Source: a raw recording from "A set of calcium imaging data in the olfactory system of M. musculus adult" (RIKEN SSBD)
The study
Two-photon GCaMP imaging in living adult mice at several stages of the olfactory system (sensory neurons, their axon terminals in glomeruli, mitral/tufted cells), comparing activity during nasal airflow and during odors at several dilutions.

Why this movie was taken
It is one odor trial of many, in a tracheotomized mouse with artificial sniffing (one cycle per 0.6 s, inferred). GCaMP3, brighter when calcium rises, is imaged in mitral/tufted cells, probably their dendrites in glomeruli (inferred). Odor: butyric acid 1:100 (inferred from the file label), for 12 s. Stimulus times were not recorded; onset is inferred at about 55 s, so the end would be near 67 s. Both panels show the same 433 x 24 µm strip, 0.66 µm per displayed pixel. Top: fluorescence, lightly smoothed. Bottom: dF/F against the 48-53 s mean, blurred by 4 µm: black no change; red, yellow, white increasing rises (+30, +80, +150% or more); blue, cyan falls (-25, -50%). Frames are 0.101 s apart, each the mean of 3 scans, covering 48.0-75.9 s of an 81 s recording. No motion or bleaching correction.

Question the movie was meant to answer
Does fluorescence in this strip change around the odor exposure, and if so where, when and in which direction, and does it follow the sniff cycle?

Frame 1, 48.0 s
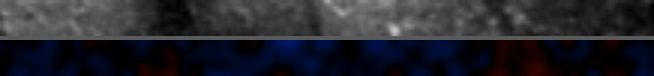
Mitral and tufted cells, the output neurons of the olfactory bulb, are probably being imaged here where their apical dendrites branch inside glomeruli. Each glomerulus collects axons from sensory neurons sharing one odorant receptor. Those axons release glutamate onto the tufts, while local interneurons inhibit both axons and tufts, so an odor can raise calcium in one glomerulus and lower it in its neighbour. In other work, nasal airflow alone also drives many sensory neurons mechanically, giving mitral/tufted cells a sniff-locked rhythm before any odor arrives. Because the mouse breathes through its trachea, the artificial sniff sets nasal airflow independently of breathing. The trial asks how butyric acid changes that activity.

The cells are now in their pre-odor state, about 7 s before the inferred onset. GCaMP3 shows broad patches of fine-textured neuropil separated by darker gaps, probably neighbouring glomeruli with a vessel or unlabelled tissue between them, plus one small bright spot that could be a dendrite or cell body. Calcium signal sits close to baseline: slightly below it along much of the strip, slightly above it in a few places, with no strongly active glomerulus. These weak differences could reflect sniff phase, spontaneous firing or detector noise; one frame cannot separate them.

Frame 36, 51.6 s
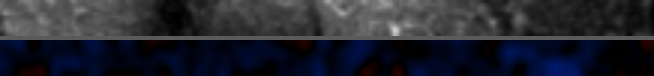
The mitral and tufted cells already follow the sniff before any odor arrives. In the bright neuropil, calcium swings about 5% above and below baseline every 0.6 s, for six regular cycles between 48.0 and 51.6 s. The patch between the two dark gaps swings about 3% and peaks roughly 0.1 s later, while the neuropil at either end of the strip swings only about 2%. In other work, mitral and tufted cells also lock to the sniff without odor, partly because airflow itself stimulates sensory neurons (PMC7378796). Each puff probably releases a little glutamate onto these tufts, and calcium is cleared before the next.

The timing changes abruptly at the gap between the late patch and the bright neuropil, as expected if they are two glomeruli fed by different sensory axons. Tissue moving with each puff would explain this poorly: sideways movement is well under a micrometre, the regions peak at different moments, and the bright neuropil rises and falls as a whole. A small focus change cannot be excluded. No glomerulus yet shows a lasting rise or fall, so any odor response must be judged against this moving baseline.

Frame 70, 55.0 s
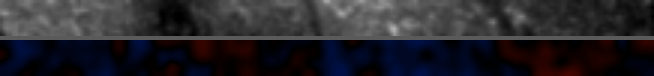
The mitral and tufted cells keep their weak sniff rhythm up to the inferred onset, and one region briefly joins it more strongly. The bright neuropil still swings about 4-7% to either side of baseline each cycle. The dim tissue beyond the bright spot, which had pulsed only a few percent, reaches about +9% at 53.6 s and +8% at 54.2 s, then is near baseline by 54.5 s and only about +3% at 55.0 s. The patch between the gaps also peaks, near +6%, at 54.3 s as part of its own late rhythm.

Two pulses one sniff apart, ending half a second before the inferred onset, are not the start of an odor response. More probably this glomerulus's airflow-driven input, or its own excitability, fluctuates from sniff to sniff; a trace of odor in the line is possible. The slight dip in the bright neuropil at 55.0 s is a trough of its regular rhythm, so it is not inhibition.

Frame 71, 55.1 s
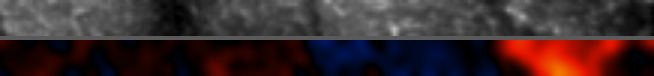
Mitral and tufted cells in one putative glomerulus have begun a strong, nearly synchronous calcium rise. Within one 0.1 s frame, GCaMP3 in the dim tissue beyond the bright spot climbs from about +3% to an average of +27%, and beyond +40% toward the strip's edge. The active zone spans roughly 80 µm, a plausible mouse glomerulus, and its raw fluorescence brightens too. The bright spot stays in place, arguing against tissue movement.

The likely cause is a volley of glutamate from sensory axons sharing a receptor that responds to butyric acid. In other work, depolarized tufts admit calcium through NMDA receptors and voltage-gated channels, while glutamate spillover and gap junctions synchronize sister cells. The jump is about three times its largest pre-odor pulse and has not finished rising, so odor is now the leading explanation.

The neighbouring bright neuropil is about 5% below baseline, the usual trough of its airflow rhythm, so it shows neither an odor response nor inhibition. The responding glomerulus therefore starts before its neighbour's airflow pulse is due: odor seems to drive it earlier in the sniff than airflow does.

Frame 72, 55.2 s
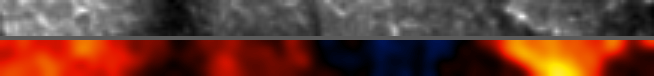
A second putative glomerulus, at the opposite end of the strip, has now joined the response. Its mitral/tufted dendrites go from near baseline to roughly +30 to +45% within one frame, across about 90 µm of neuropil whose raw GCaMP3 signal also brightens. The first glomerulus keeps climbing, to around +80% at its core. The patch between the gaps strengthens modestly, while the bright neuropil beside it stays slightly below baseline, so a strip-wide brightness change or movement cannot explain this pattern.

The two ends probably receive axons carrying different receptors, both driven by the same inhalation. Their lag of about 0.1 s could reflect receptor sensitivity or where the odor arrives first in the nose; in other work, glomeruli activate in an odor-specific order within a sniff. GCaMP3's slow, nonlinear rise could also make a weaker response appear later. The middle patch may have weak input or collect out-of-focus light from active neighbours.

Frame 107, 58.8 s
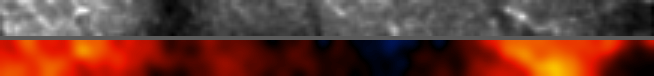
The two responding glomeruli now pulse with every sniff, and only the first adapts strongly. Mitral/tufted calcium rises and falls every 0.6 s in both. The first glomerulus peaks at an average of about +85% at 55.9 s, then a little lower each cycle, to +58% by 58.2 s; its troughs fall further, from about +64% to +25%. The second peaks near +90% at 55.9 s, then holds peaks of +74-80% and troughs of +29-36%. It keeps peaking slightly less than 0.1 s after the first.

Each artificial inhalation probably delivers a new glutamate volley, and calcium is only partly cleared before the next. In the first glomerulus the standing level under the pulses fades most, so a tonic part of its drive seems to adapt while the sniff-by-sniff part persists. Sensory desensitization or local inhibition could do this. In other work, glomeruli differ widely in how much their mitral/tufted output adapts (PMC8474650). Bleaching fits poorly, because the second glomerulus changes so much less.

The patch between the gaps pulses to about +25% after both of them. The bright neuropil pulses too, between about -5% and +10%, so it is not silent; its brief dips are troughs, not sustained inhibition.

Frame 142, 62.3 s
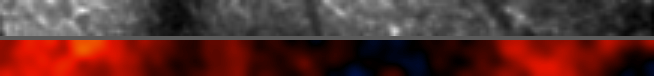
The mitral/tufted cells go on firing one calcium pulse per sniff, as adaptation in the first glomerulus slows. Its peaks decline from about +54% to +42% and its troughs from about +21% to +17-20%. The second glomerulus declines less in proportion, from peaks near +74% to about +65%, over troughs that stay near +30%. Neither takes a sudden step down, so no new inhibition switches on here; glutamate drive weakens gradually or is steadily opposed.

The order within each sniff stays fixed: first glomerulus, then the second slightly less than 0.1 s later, then the bright neuropil and last the patch between the gaps. In other work, inhalation-linked glutamate signals reach different glomeruli with latencies spread over more than 100 ms and consistent from sniff to sniff (PMC8059884), so sensory input alone could set this order.

The weaker regions diverge. Pulses in the patch between the gaps shrink slightly, from about +25% to +18-20%, while those in the bright neuropil grow, from about +8% to +12%. Opposite trends in neighbouring glomeruli rule out strip-wide bleaching as their common cause.

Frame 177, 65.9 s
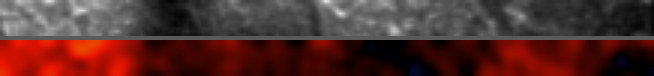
The two responding glomeruli reach a steady rhythm while the bright neuropil is slowly recruited. Mitral/tufted calcium in the first glomerulus pulses to about +38-42% each sniff, its adaptation nearly complete, although its troughs still slip from about +20% to +13%. The second pulses to about +59-67% over troughs of +22-30%. The two do not move in opposite directions; they rise and fall slightly less than 0.1 s apart, so a single moment can catch one rising and the other falling.

The bright neuropil now reaches about +15-19% in each cycle, against about +5% before odor, peaking about 0.1 s after the first glomerulus and returning almost to baseline in between. Its input strengthens over many sniffs while the first glomerulus's has weakened. In other work, repeated inhalations of one odor produce both facilitating and adapting glutamate signals in different glomeruli (PMC8059884). Release from inhibition as its neighbour adapts could also explain this. The tissue has drifted sideways by only about half a micrometre, so movement is a poor explanation for its larger regular pulses, although a slow focus change could add to them.

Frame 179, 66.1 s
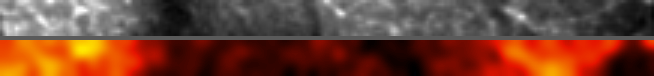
A new sniff-driven calcium pulse begins in the mitral/tufted dendrites of both responding glomeruli, the nineteenth since odor onset. The first glomerulus leads, climbing from about +13% at 65.9 s to +26% by 66.0 s and +38% by 66.1 s. The second barely moves at first, from about +27% to +29%, then jumps to +52%. Raw GCaMP3 brightens in both while the middle patch and bright neuropil stay below +10%, so neither movement nor strip-wide brightening explains it.

The sensory axons have probably just released glutamate again. The pulse comes 18 cycles after the 55.1 s onset, to within a frame, and keeps almost the same short lag between the glomeruli. The lag therefore reflects a stable difference in receptor or input timing rather than slow arrival of the odor at the start. It is also not a matter of strength: the first glomerulus leads although its pulse is now the weaker of the two. Each still starts from above baseline, because calcium, or GCaMP3's hold on it, has not fully cleared since the last volley.

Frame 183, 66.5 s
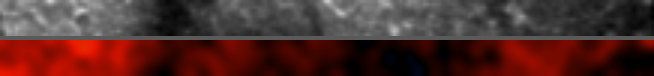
The mitral/tufted dendrites complete the falling half of this calcium pulse well within one sniff cycle. The first glomerulus peaks near +38% at 66.1 s and sinks to about +13%; the second peaks near +60% at 66.2 s and drops to about +23%. Glutamate release has probably subsided, letting pumps and exchangers clear calcium, perhaps helped by local inhibition. The residual signal suggests incomplete clearance, or GCaMP3 still releasing its calcium, before the next volley.

The weaker glomeruli peak while the strong ones are already falling. The bright neuropil reaches about +14% at 66.3 s, and the patch between the gaps about +18% at 66.3-66.4 s; both then fade. Out-of-focus light from their neighbours fits this timing poorly, and both had their own sniff rhythm before odor, the patch also lagging then. Late sensory input of their own is more likely, with excitation relayed by local circuits as an alternative. The fixed sequence spreads one inhalation over about 0.2 s of staggered output from adjacent glomeruli.

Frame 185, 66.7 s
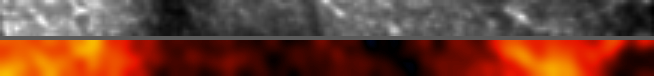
The mitral/tufted dendrites begin their twentieth calcium pulse of the odor, again 0.6 s after the last. The first glomerulus leads, averaging about +13%, then +25% at 66.6 s and +41% at 66.7 s. The second gains only about 2% at first, then jumps from about +25% to +48%. Short, thin processes in both brighten in raw GCaMP3, so they are probably dendrites filling with calcium.

The same order and strength as in the preceding cycles suggest that each artificial inhalation triggers a fresh glutamate volley, with input timing set separately for each glomerulus. A free-running local oscillator is unlikely, because the bright neuropil kept this period from before odor right through it, although airflow was not recorded. Odor has probably not yet left the nose, since this pulse is no weaker than the one before.

The middle patch stays near +6% and the bright neuropil near baseline while the first glomerulus surges, again arguing against out-of-focus light.

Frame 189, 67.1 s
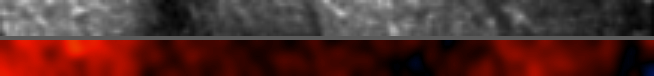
The mitral/tufted dendrites complete the twentieth calcium pulse at full strength, so odor drive lasts until about the inferred end. The first glomerulus peaks near +41% at 66.7 s and falls to about +13% by 67.1 s. The second peaks one frame later, near +64%, and falls to about +24%. Glutamate release subsides and calcium is partly cleared, as in every cycle before.

The bright neuropil peaks later again, near +18% on average and +30% beside the gap at 66.9 s, then falls to about +4%; the middle patch peaks near +16% at the same time. The tissue slides sideways by about 2-3 µm at 66.9-67.0 s and returns by 67.1 s, perhaps a small movement of the animal, so fine structures cannot be compared in those two frames. The bright neuropil's pulse has the size and timing of those in recent cycles, however, so movement did not create it. Late sensory input or excitation relayed by local circuits could explain it.

Twenty pulses at 0.6 s fill 12 s, the stated odor exposure. The next volley, due around 67.2 s, will show whether the odor has gone.

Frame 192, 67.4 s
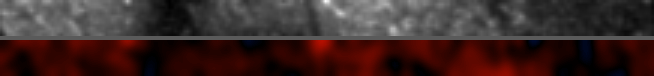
The expected twenty-first pulse does not arrive in strength, so odor-driven glutamate release onto the mitral/tufted tufts has ended, close to the inferred offset. On the rhythm so far, the first glomerulus should have surged at about 67.2-67.3 s and the second within the next 0.1 s. Instead the first falls from about +13% to +3% by 67.4 s, and the second from about +24% to +7%, as raw GCaMP3 dims. Without a new volley, clearance runs past the earlier troughs, so much of the residual signal between sniffs was incomplete decay.

The sniff itself probably continues. The bright neuropil still rises, to about +8% at 67.3-67.4 s, close to its usual time but well below its recent +14-19% pulses. The flank between it and the first glomerulus rises too, to about +15%. Airflow-driven input like that before odor could do this, with a trace of leftover odor possible. If airflow is unchanged, most of the big pulses in the two strong glomeruli needed butyric acid, and so did the extra strength the bright neuropil had gained.

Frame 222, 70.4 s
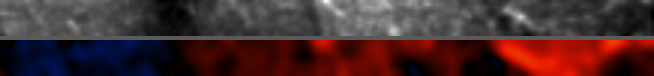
The two glomeruli that responded to odor part ways after it ends. The second glomerulus's mitral/tufted calcium falls through baseline and settles about 4-5% below it from 68.0 s, with almost no sniff pulse left. Local inhibition, afterhyperpolarization or desensitized sensory axons could hold it there. The dip is small, and slow bleaching may add to it, although other regions do not fall with it.

The first glomerulus goes almost quiet, then resumes a rhythm that grows sniff by sniff: about +5% at 68.0 s, +6% at 68.6 s, +10% at 69.2 s, +19% at 69.8 s and +24% at 70.4 s, with troughs near or a little above baseline. During odor it led the bright neuropil by about 0.1 s; now the two peak almost together. That return toward pre-odor timing favours airflow-driven input over leftover odor, and the two quiet seconds could be recovery of sensory axons or dendrites from adaptation. Yet its pulses are now larger than before odor, so heightened excitability or an off-response is also possible.

The bright neuropil pulses at about +6 to +11% throughout, showing that the sniff never stopped.

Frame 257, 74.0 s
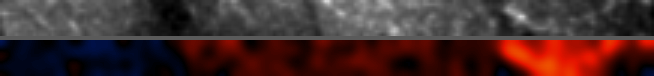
The mitral/tufted cells settle into a lasting post-odor rhythm that only some glomeruli share. The first glomerulus pulses every 0.6 s between about +7-12% and +24-29%, steadily from 70.4 to 74.0 s, several times its usual pre-odor swing. The bright neuropil and the middle patch pulse as well, up to about +6-15% and +7-10%, with the middle patch last as before odor. The second glomerulus stays about 5% below baseline with hardly any pulse.

Airflow-driven glutamate release, now stronger in the first glomerulus than before odor, would explain a rhythm without butyric acid; a trace of odor left in the nose remains possible. Troughs that stay above baseline suggest incomplete clearance between sniffs or some continuing calcium entry. The second glomerulus was hardly airflow-driven before odor, so losing its odor-driven pulses was expected, and only its small standing dip needs inhibition or reduced sensory drive.

The tissue has drifted sideways by less than a micrometre since the start. A slow focus change could alter the standing levels, but hardly the 0.6 s pulses.

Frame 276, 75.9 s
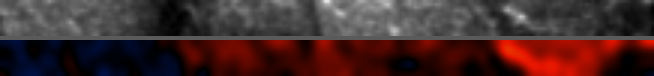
The mitral/tufted cells keep their post-odor sniff rhythm to the end. The first glomerulus pulses to an average of about +28-33%, near +40% at its brightest, and falls to +9-11% between sniffs. The bright neuropil pulses weakly with it, from about -2% to +9-11%. The middle patch again peaks about 0.1 s later, between about 0 and +11%. The second glomerulus stays about 3-5% below baseline, with a hint of slow recovery.

Each airflow puff probably still drives sensory axons mechanically, perhaps with a little residual odor, and calcium clears in between. The rhythm has the period seen before odor, and the late patch keeps its pre-odor lag, so the sniff pattern was not created by butyric acid. What has changed is its strength in the first glomerulus, which pulses several times more than before odor. Greater excitability of its tufts or more glutamate per puff could explain this.

Tissue moving in focus with each puff cannot be fully excluded. It should disturb the whole strip at once, yet the second glomerulus hardly pulses and the middle patch peaks late.

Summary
Mitral and tufted cells receive glutamate from sensory axons in glomeruli, and local interneurons shape that input. Before odor (48.0-55.0 s) their GCaMP3 signal, probably from apical dendrites, already pulsed every 0.6 s: about 5% either way in the bright neuropil, less elsewhere, and later in the patch between the gaps. At 55.1 s the putative glomerulus beyond the bright spot rose abruptly; a second, at the opposite end, followed at 55.2 s. Each then fired 20 pulses, one per inferred sniff, the first glomerulus slightly less than 0.1 s ahead. Each inhalation probably delivered a new glutamate volley, with calcium partly cleared in between. The first glomerulus's peaks fell from about +85% to +38-41%; the second's fell only from about +75-90% to +60-65%, while pulses in the bright neuropil grew from about +5% to +15-19%. The next strong pulse failed at 67.2-67.4 s, near the inferred offset. The second glomerulus then settled 3-5% below baseline, almost without pulses. The first was nearly quiet for two seconds, then resumed pulses that reached about +25-33%.

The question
Largely answered. Fluorescence rises strongly at the inferred odor exposure (from 55.1-55.2 s to 67.0 s) in two putative glomeruli and weakly in the patch between the gaps; the bright neuropil is recruited slowly. No region shows a sustained fall during odor, and only the second glomerulus ends slightly below baseline afterwards. Activity has a regular period of 0.60 s before, during and after odor, with a different timing in each region, so it almost certainly follows the sniff. Odor therefore did not create the rhythm; it greatly enlarged it and shifted its timing in the first glomerulus. Airflow and odor times were not recorded, so locking to flow is inferred. Three repeat trials of the same field show the same onset order, adaptation, offset and post-odor rhythm. No blank trial was available.

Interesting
1. Odor moved the first glomerulus earlier within the sniff. Its weak pre-odor pulses came about 0.05 s after those of the bright neuropil; during odor it led by about 0.1 s; afterwards the two nearly coincided. All four trials agree. I am fairly sure of the shift, although the pre-odor pulses are weak, and unsure of its cause: stronger, faster sensory drive or altered inhibition. Record airflow, scan faster, vary concentration and image sensory axon terminals too.

2. After odor, the first glomerulus went quiet for about two seconds, then pulsed several times more strongly than before odor, while the second stayed slightly low. This repeats in all four trials, which makes chance movement unlikely. Heightened excitability, an off-response or residual odor could explain it. Compare blank trials, varied odor durations and purged airflow, with a calcium-independent reference fluorophore.

3. One odor produced strong adaptation, little adaptation and slow growth in neighbouring glomeruli, and in the first glomerulus the standing level faded more than the pulses. In other work, glutamate input facilitates or adapts differently across glomeruli (PMC8059884), and mitral/tufted output can adapt while sensory input stays stable (PMC8474650). Confidence in the pattern is high, in its origin low. Simultaneous glutamate and calcium imaging could separate input changes from local suppression.

